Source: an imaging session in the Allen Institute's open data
# A sprinting mouse brakes, and its visual cortex goes quiet

This mouse was learning to lick when a picture changed, and it did the task at a sprint. It ran for 93% of the hour, at a median of 62 cm/s, and covered about two kilometres. To lick, it first stopped. That habit splits each decision into steps that can be timed. Neurons in primary visual cortex (V1) signalled a change after about 60 ms. The legs began to brake at about 120 ms. The wheel came to rest near 480 ms, and the tongue followed.

The surprise is how quickly V1 followed the stop. Half of its recorded neurons dropped in activity for about half a second, whether or not the mouse went on to lick. When the mouse saw a change and kept running, this lull was all but absent. Much of it looks like the known boost from running, abruptly withdrawn. In this animal the stop left a larger mark on mean activity than the change that prompted it.

## The circuit and the experiment

Signals from the eye reach V1 through the thalamus, arriving mainly in layer 4 and the lower part of layer 3. They pass upward to layers 2 and 3, which send them to other cortical areas. Local inhibitory neurons shape each step, and running is known to strengthen visual responses.

The mouse, a six-month-old female, carried the fast calcium indicator jGCaMP8s in neurons of all classes, tethered to ribosomes to keep the signal in cell bodies. Excitatory and inhibitory cells are therefore mixed, and most are presumably excitatory. Two-photon imaging followed 3,927 neurons in a column 400 µm wide, at eight depths from 42 to 320 µm, about 9.5 times a second. Activity is given as ΔF/F, the percentage by which a cell's fluorescence exceeds its baseline. Flashes drifted relative to the imaging frames, so averages resolve events much shorter than a frame.

One of eight natural pictures flashed for 250 ms every 750 ms, with grey between. After a variable number of repeats the picture changed, and a lick 150 to 750 ms later earned water. This was a training session, with no omitted flashes. Five minutes of grey came before and after the task, and ten showings of a 30-second film closed the session.

The ordinary results held. Repeated flashes excited 57% of neurons, and 74% distinguished among the pictures. That share rose from 54% at 81–122 µm to 91% at 240–320 µm, in line with the rise in responsiveness with depth reported by O'Herron and colleagues (2020). All measurements below come from this one session.

## 1. The legs report changes that the tongue misses

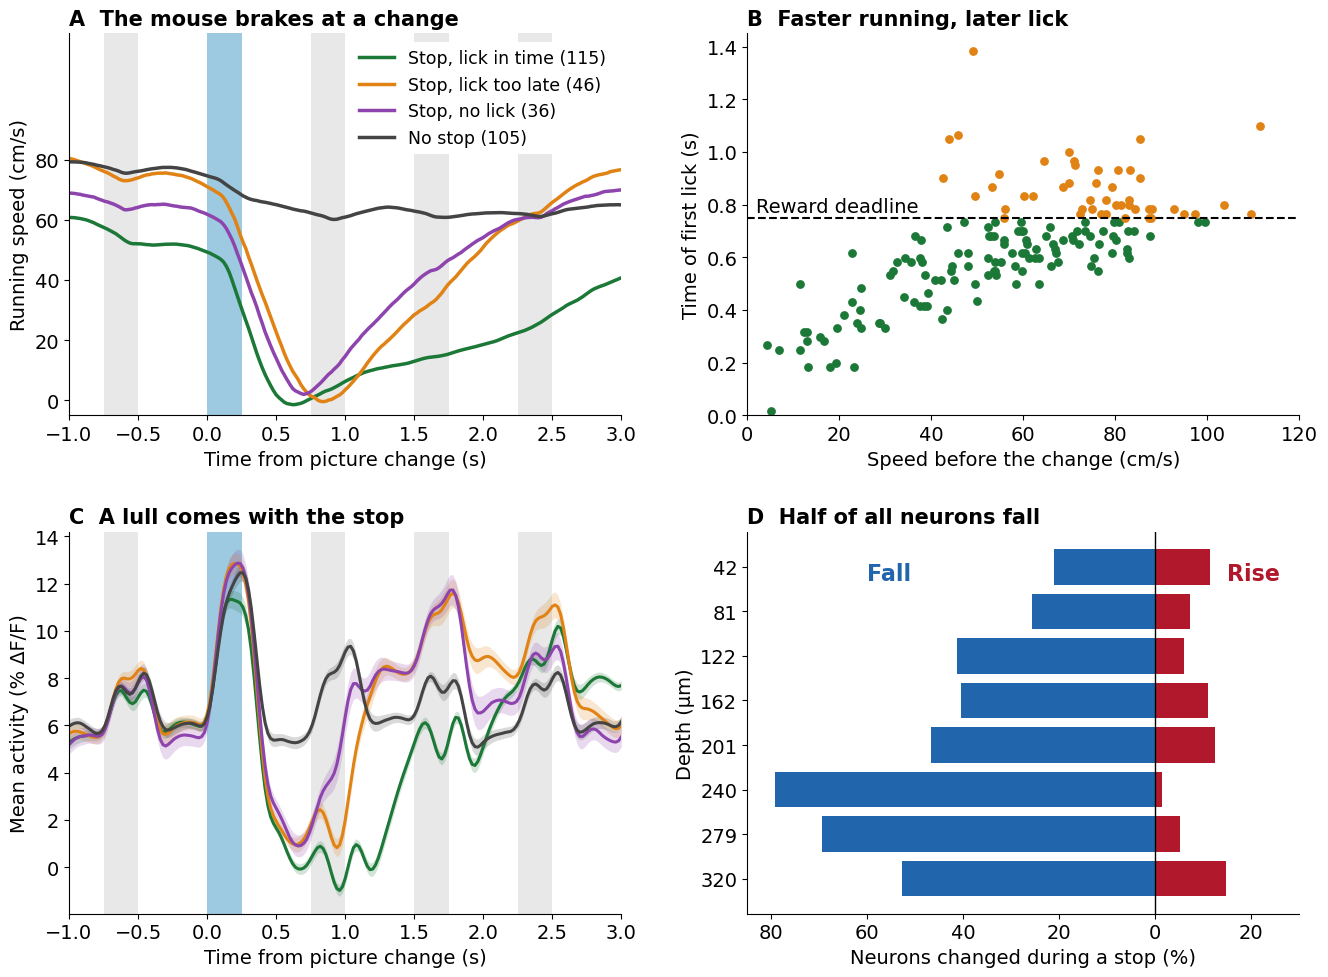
By the task's own score the mouse did poorly. It licked in time on 119 of 302 changes (39%), against 3 of 42 sham changes in which the picture stayed the same. The wheel gives a better account (panel A; shaded bands are flashes, and blue is the change). Counting a loss of more than half its speed as a stop, the mouse stopped for 197 changes (65%) and only 5 shams (12%). Of the 183 changes scored as misses, 82 drew a stop, and 46 of those also drew a lick that came too late.

Braking began at about the same time from slow and fast runs, and shed roughly 130 cm/s each second. The first lick came a median of 130 ms after the wheel came to rest. Each extra 10 cm/s of running therefore went with a lick 61 ms later (panel B; correlation 0.70). The mouse earned water on 71% of changes in the slowest quarter of trials and on 11% in the fastest.

The likely cause is mechanical: a fixed braking force needs longer to cancel a higher speed. That is not the whole explanation, because the fastest runs also produced fewer stops (38% against 80%). Still, nearly half of this animal's misses came with evidence that it had noticed the change.

## 2. A stop brings a brief lull across the column

In the grey gap after a change that drew a stop, mean activity fell from its usual 5.5% ΔF/F to 0.6% (panel C). After changes the mouse ran through, it barely moved, from 5.7% to 5.3%. Activity fell reliably in 50% of neurons and rose in 8%. The lull was uneven in depth, involving 26% of neurons at 81 µm, 79% at 240 µm and 53% at 320 µm (panel D).

The lull needed neither water nor licking. Activity fell by 5.3 points of ΔF/F on rewarded stops, 4.3 on stops with a late lick and 4.5 on stops with no lick. It lasted longest after a reward, when the mouse was slow to set off again. It did not need a change either. In 101 stops made during ordinary repeats, most of them with a lick, activity fell by 4.7 points in much the same cells (correlation across neurons 0.81).

What mattered most was whether the mouse ran, not how fast. Mean activity changed little between 20 and 80 cm/s, but was 4 to 5 points lower below 10 cm/s. Stops from slow and fast runs gave similar lulls as the wheel came to rest, and slowing by about 23 cm/s without stopping cost less than 1 point. In nine long pauses, all with some licking, activity stayed 2 to 3 points below its running level. Much of the lull is thus the familiar difference between running and standing, arriving within a few hundred milliseconds. The change of pace adds to it: at the same moderate speed, activity was about 3.5 points lower during braking than during acceleration.

Vision was weakened during the lull but not lost. The picture-specific pattern evoked by the next flash had 56% of its usual strength, much as in longer standstills, against 95% when the mouse kept running. It still identified the picture. After unrewarded stops, activity overshot by about 4 points as the mouse sped up again.

Hard braking can shift the brain under the microscope, and some shift probably occurred. Bright, nearly inactive cells brightened or dimmed by up to about 8%, but their average change was close to zero. The fall was concentrated in active neurons: 11.9 points in the most active tenth, against 0.3 in the least active. Large, sudden calcium transients also became 55% rarer, although not at the deepest level. Movement is a poor explanation for the lull as a whole, but it may account for some of the cells that rose and may distort the depth profile.

The mechanism is a guess. Stopping may withdraw the excitation that accompanies running, or recruit inhibition. Context mattered: some two dozen stops in front of a plain grey screen lowered activity by about 1 point or less, against 4.6 for equally gentle stops during the task. That contrast is unexplained. In other mice, running boosted excitatory V1 neurons little in darkness, but nearly as much on a grey screen as with gratings (Pakan and colleagues, 2016). No eye or pupil measurements were available, so a blink, an eye movement or a quick shift in arousal could contribute.

## 3. Upper neurons barely answer the onset of a repeated picture

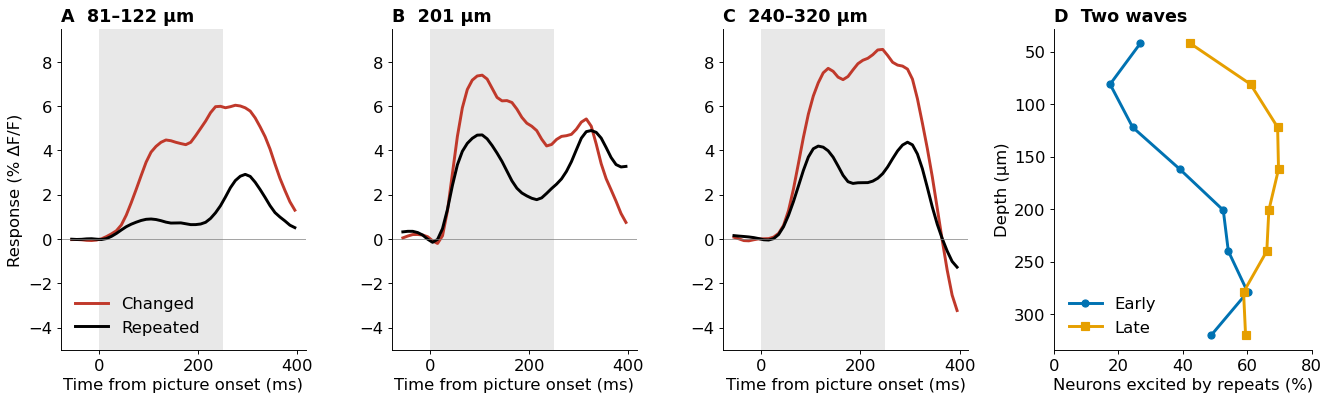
Among the densely packed levels, the visual response appeared first in the middle of the column. At 201 µm it reached half its early peak in 46 ms. It took 52 ms at 162 µm, 64 ms at 122 µm and 77 ms at 81 µm. Going downward the order was less tidy: 82 ms at 240 µm, then 72 and 58 ms at the two deepest levels. The sparse neurons at 42 µm, probably in layer 1, also broke the order, responding about as early as those at 201 µm. The quick response at 201 µm suggests that this level receives thalamic input. That depth is shallow for layer 4, however, and no anatomy confirms it.

When the picture was a repeat, little of this early wave appeared in the upper neurons, at 81–122 µm (panels A to C; shading marks the picture). Between 60 and 165 ms they responded with 0.8% ΔF/F to a repeat and 3.6% to a change, a 4.6-fold difference. At 201 µm the values were 3.9% and 6.8%, a 1.7-fold difference, and the deeper neurons were similar. A change added nearly the same amount at each of these levels, just under 3 points. The upper neurons stand out because they add it to almost nothing.

The extra response appeared about 60 ms after the change, well before braking. Its early part lasted for one flash. On changes the mouse ran through, the column's early response was 4.9% to the new picture and 2.7% to its first repeat, against about 2.5% beforehand.

The probable mechanism is adaptation of the inputs that the last picture used. A new picture reaches rested synapses, and the firing threshold of upper neurons could turn that modest advantage into a sharp contrast. A model built on depressing synapses reproduces the adaptation seen in this task (Hu and colleagues, 2021).

## 4. A second wave rises before the picture ends

The upper neurons did respond to repeats, but late. At 81–122 µm a second wave began near 200 ms and peaked near 295 ms, at about three times the height of the first. It excited 65% of these neurons, whereas the early wave excited 21% (panel D). Deeper neurons showed two waves of about equal height.

A peak just after the picture vanishes looks like a response to its disappearance, but the timing argues against that. The picture ended at 250 ms, and even the fastest neurons needed 30 to 40 ms to respond to the screen. The upper wave had completed 90% of its rise by 275 ms. The slightly later peak at 201 µm, near 315 ms, may well include a true offset response.

The late wave carried visual content. Among 600 picture-selective upper neurons, 45% preferred the same picture in their late response to repeats as in their early response to changes; chance is 12.5%. The wave also kept its size on the 67 flashes when the mouse stood still. The response to a change peaked late too, so repetition does not simply delay these cells. It removes about four-fifths of their early response and only a little over half of the late one.

The two peaks are about 190 ms apart, one cycle of a 5 Hz rhythm. Familiar stimuli are known to evoke 5 Hz oscillations in mouse V1 (Gao and colleagues, 2021), so a rebound from inhibition is a reasonable guess. A learned expectation of the picture's end would also fit. The wave shrank from 3.0% to 2.0% ΔF/F over the hour, which gives no support to the idea that it was being learned that day.

## 5. V1 registers the changes the mouse ignores

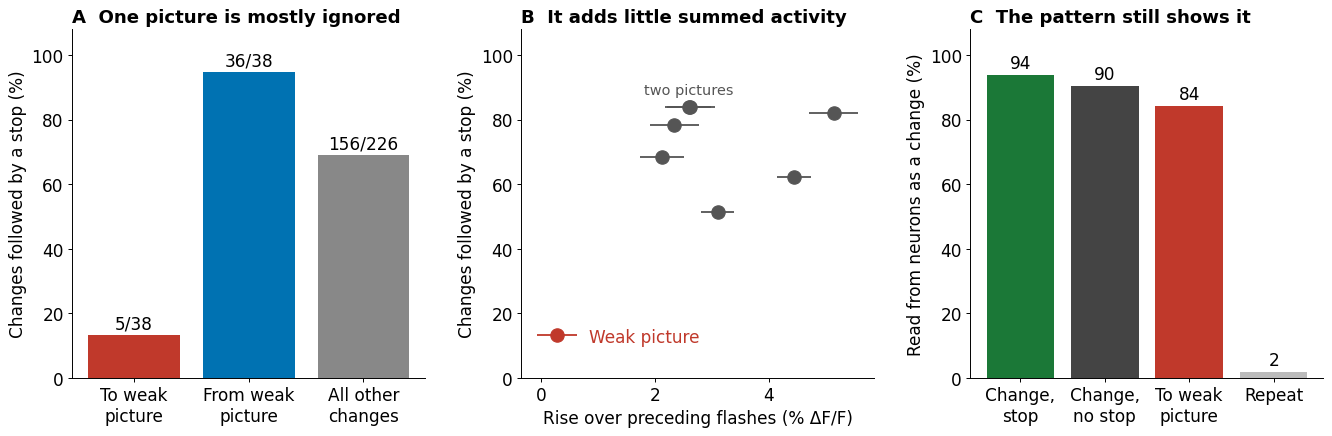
The early wave held almost everything needed to do the task. On held-out trials, a weighted sum of the neurons' early responses detected 93% of changes and mistook 2% of repeats for changes. It detected 94% of the changes that drew a stop and 90% of those that did not (panel C), although the signal was about a fifth weaker on the latter. The pattern also identified the new picture on all 302 trials. From the first third of the task to the last, stops fell from 80% to 44% of changes, while the early response grew from 5.0% to 6.0% ΔF/F. The mouse's fading performance therefore probably arose beyond this part of V1.

One picture hints at how the rest of the brain reads the signal. The mouse stopped for only 5 of 38 changes to it, yet for 36 of 38 changes away from it (panel A). The pairs of pictures were the same in both directions, so their similarity cannot explain this. Changes to this weak picture raised the column's mean early response by only 0.3 ± 0.4 points over the preceding flashes. The other seven pictures raised it by 2.1 to 5.1 points (panel B), and changes away from the weak picture raised it by 4.6. The pattern across neurons still revealed 84% of the changes to it, but late. In the first 120 ms, before braking would normally begin, it revealed only 11% of them, against 70% for the other pictures.

The mouse may be responding to a rise in total activity, or may simply miss a signal that comes weakly and late. Lopsided detection is known in this task and is partly predicted by adaptation (Hu and colleagues, 2021). Two results count against total activity as a general rule. Among the other seven pictures, the size of the early response did not predict stopping at all. And the upper neurons alone did signal the weak picture, with a rise of 2.1 points; the shortfall lay at 162 µm and below. Either idea rests on one picture, seen through one small patch of cortex.

## 6. Suppressed neurons climb in the gaps, and further when the flashes end

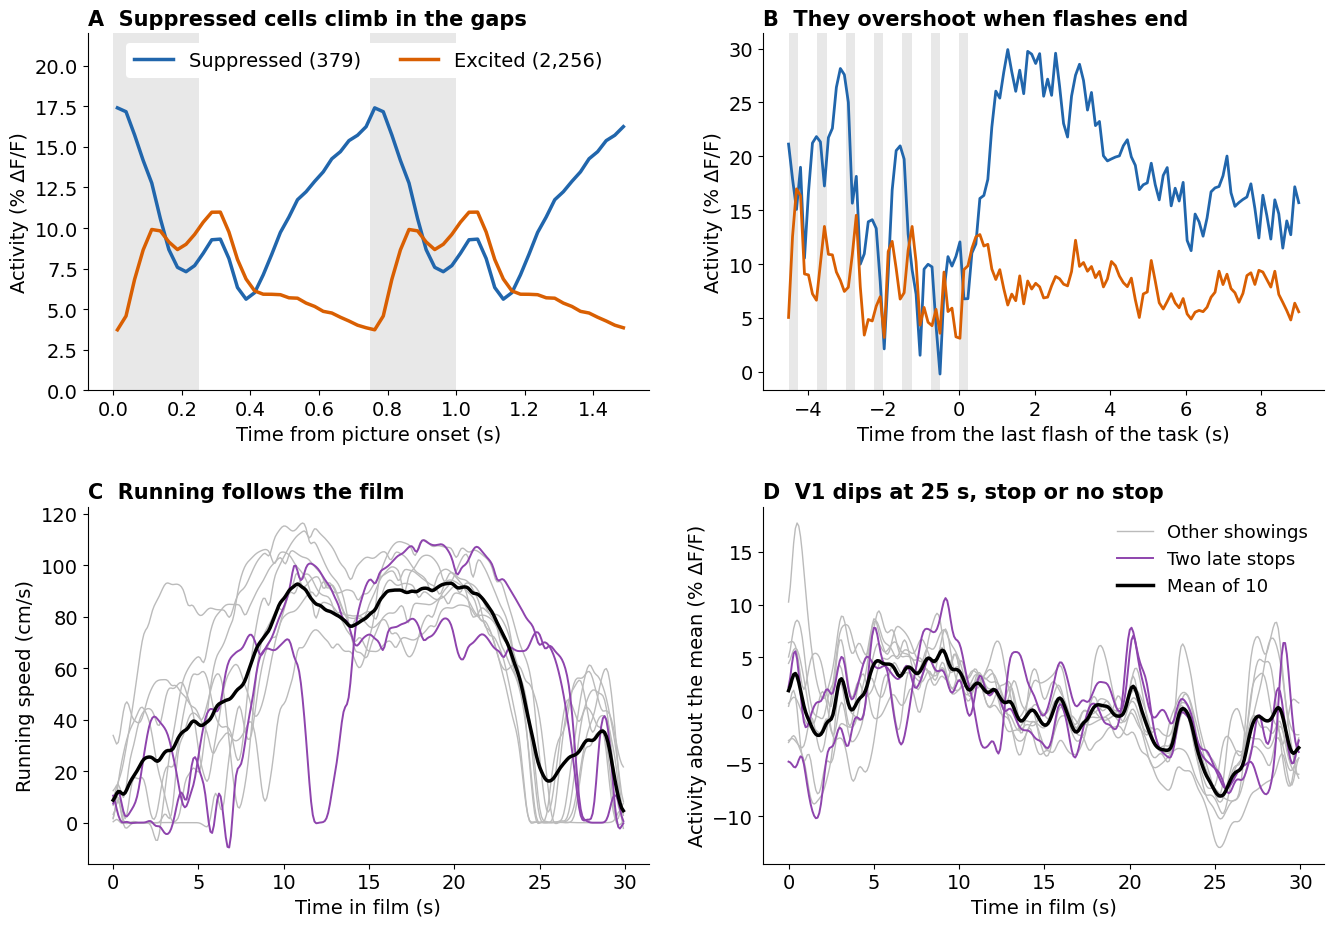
Averaged over pictures, flashes suppressed 379 neurons, or 10%. They made up 6% of cells at 81–122 µm and 16% at 279–320 µm. Their activity fell from about 17% ΔF/F at picture onset to 6% near 400 ms, then climbed steadily until the next flash (panel A, with the cycle drawn twice). The climb was the same whether the mouse was speeding up or slowing down. During stops 83% of these cells fell, against 46% of other neurons, largely because they had more to lose: 75% of other cells equally active in the gaps fell too.

The end of the task showed what happens when no flash interrupts the climb (panel B). The cells kept rising past the moment the next picture was due and averaged 27% ΔF/F from one to three seconds after the last flash, while running speed held steady. The excess faded over several seconds. During prolonged grey the same cells sat near 11%, so they had overshot their resting level. The peak exceeded every two-second stretch of the task, but later spontaneous surges on the grey screen came close to it. It is also a single event, because the task ended only once.

Inhibitory neurons that express the peptide VIP behave this way with familiar pictures. They ramp between flashes and ramp further when a flash is omitted, whereas excitatory cells of layers 2 and 3 rarely ramp (Garrett and colleagues, 2020). The group here is probably too large and too deep to consist of VIP cells alone. Rebound from picture-driven inhibition is the simplest explanation, though stray light from the screen suggests that the grey was brighter than the pictures, and some cells may be answering that. The climb was already present in the first flashes of the day, and it showed no distinct peak at the time of the missing flash.

## 7. The film steers the mouse

The closing film offered no reward and drew no licks, but the mouse ran to it in much the same way each time (panel C). It averaged 87 cm/s between seconds 10 and 22. On all ten showings it halted between seconds 24 and 28. Speed profiles correlated at 0.65 between showings, and none of 1,000 random time shifts exceeded 0.40. The pattern was there from the first showing of the day.

V1 followed the film too, with 82% of neurons repeating their time course reliably. Running still mattered: at matched moments of the film, activity averaged about 4 points lower when the mouse stood than when it ran. Mean activity reached its lowest point at 25 seconds, just as the mouse usually halted (panel D). This looks like another stopping lull, but two showings argue otherwise. On those the mouse was still running at about 70 cm/s at that moment, and activity dipped by 6 and 8 points, within the range of the other eight showings.

Most of this dip is therefore probably visual, and the same scene may prompt the halt. A guess is that the mouse matches its running to motion on the screen; the film's frames were not available to test this. Either way, the film repeated the animal's behaviour along with its visual input, so a neuron's reliability here need not be purely visual.

## What the session suggests

This column marks a changed picture within about 60 ms, with the largest proportional rise in its upper neurons, and usually does so whether or not the mouse acts. A few hundred milliseconds later, its activity depends heavily on whether the mouse has stopped. Comparing rewarded and missed trials alone would have made that later difference look like a signal of reward or of licking. The 36 stops without a lick tie it to the stop instead. Whether so sharp a lull is common, or peculiar to an animal that runs this hard, cannot be settled from one mouse.

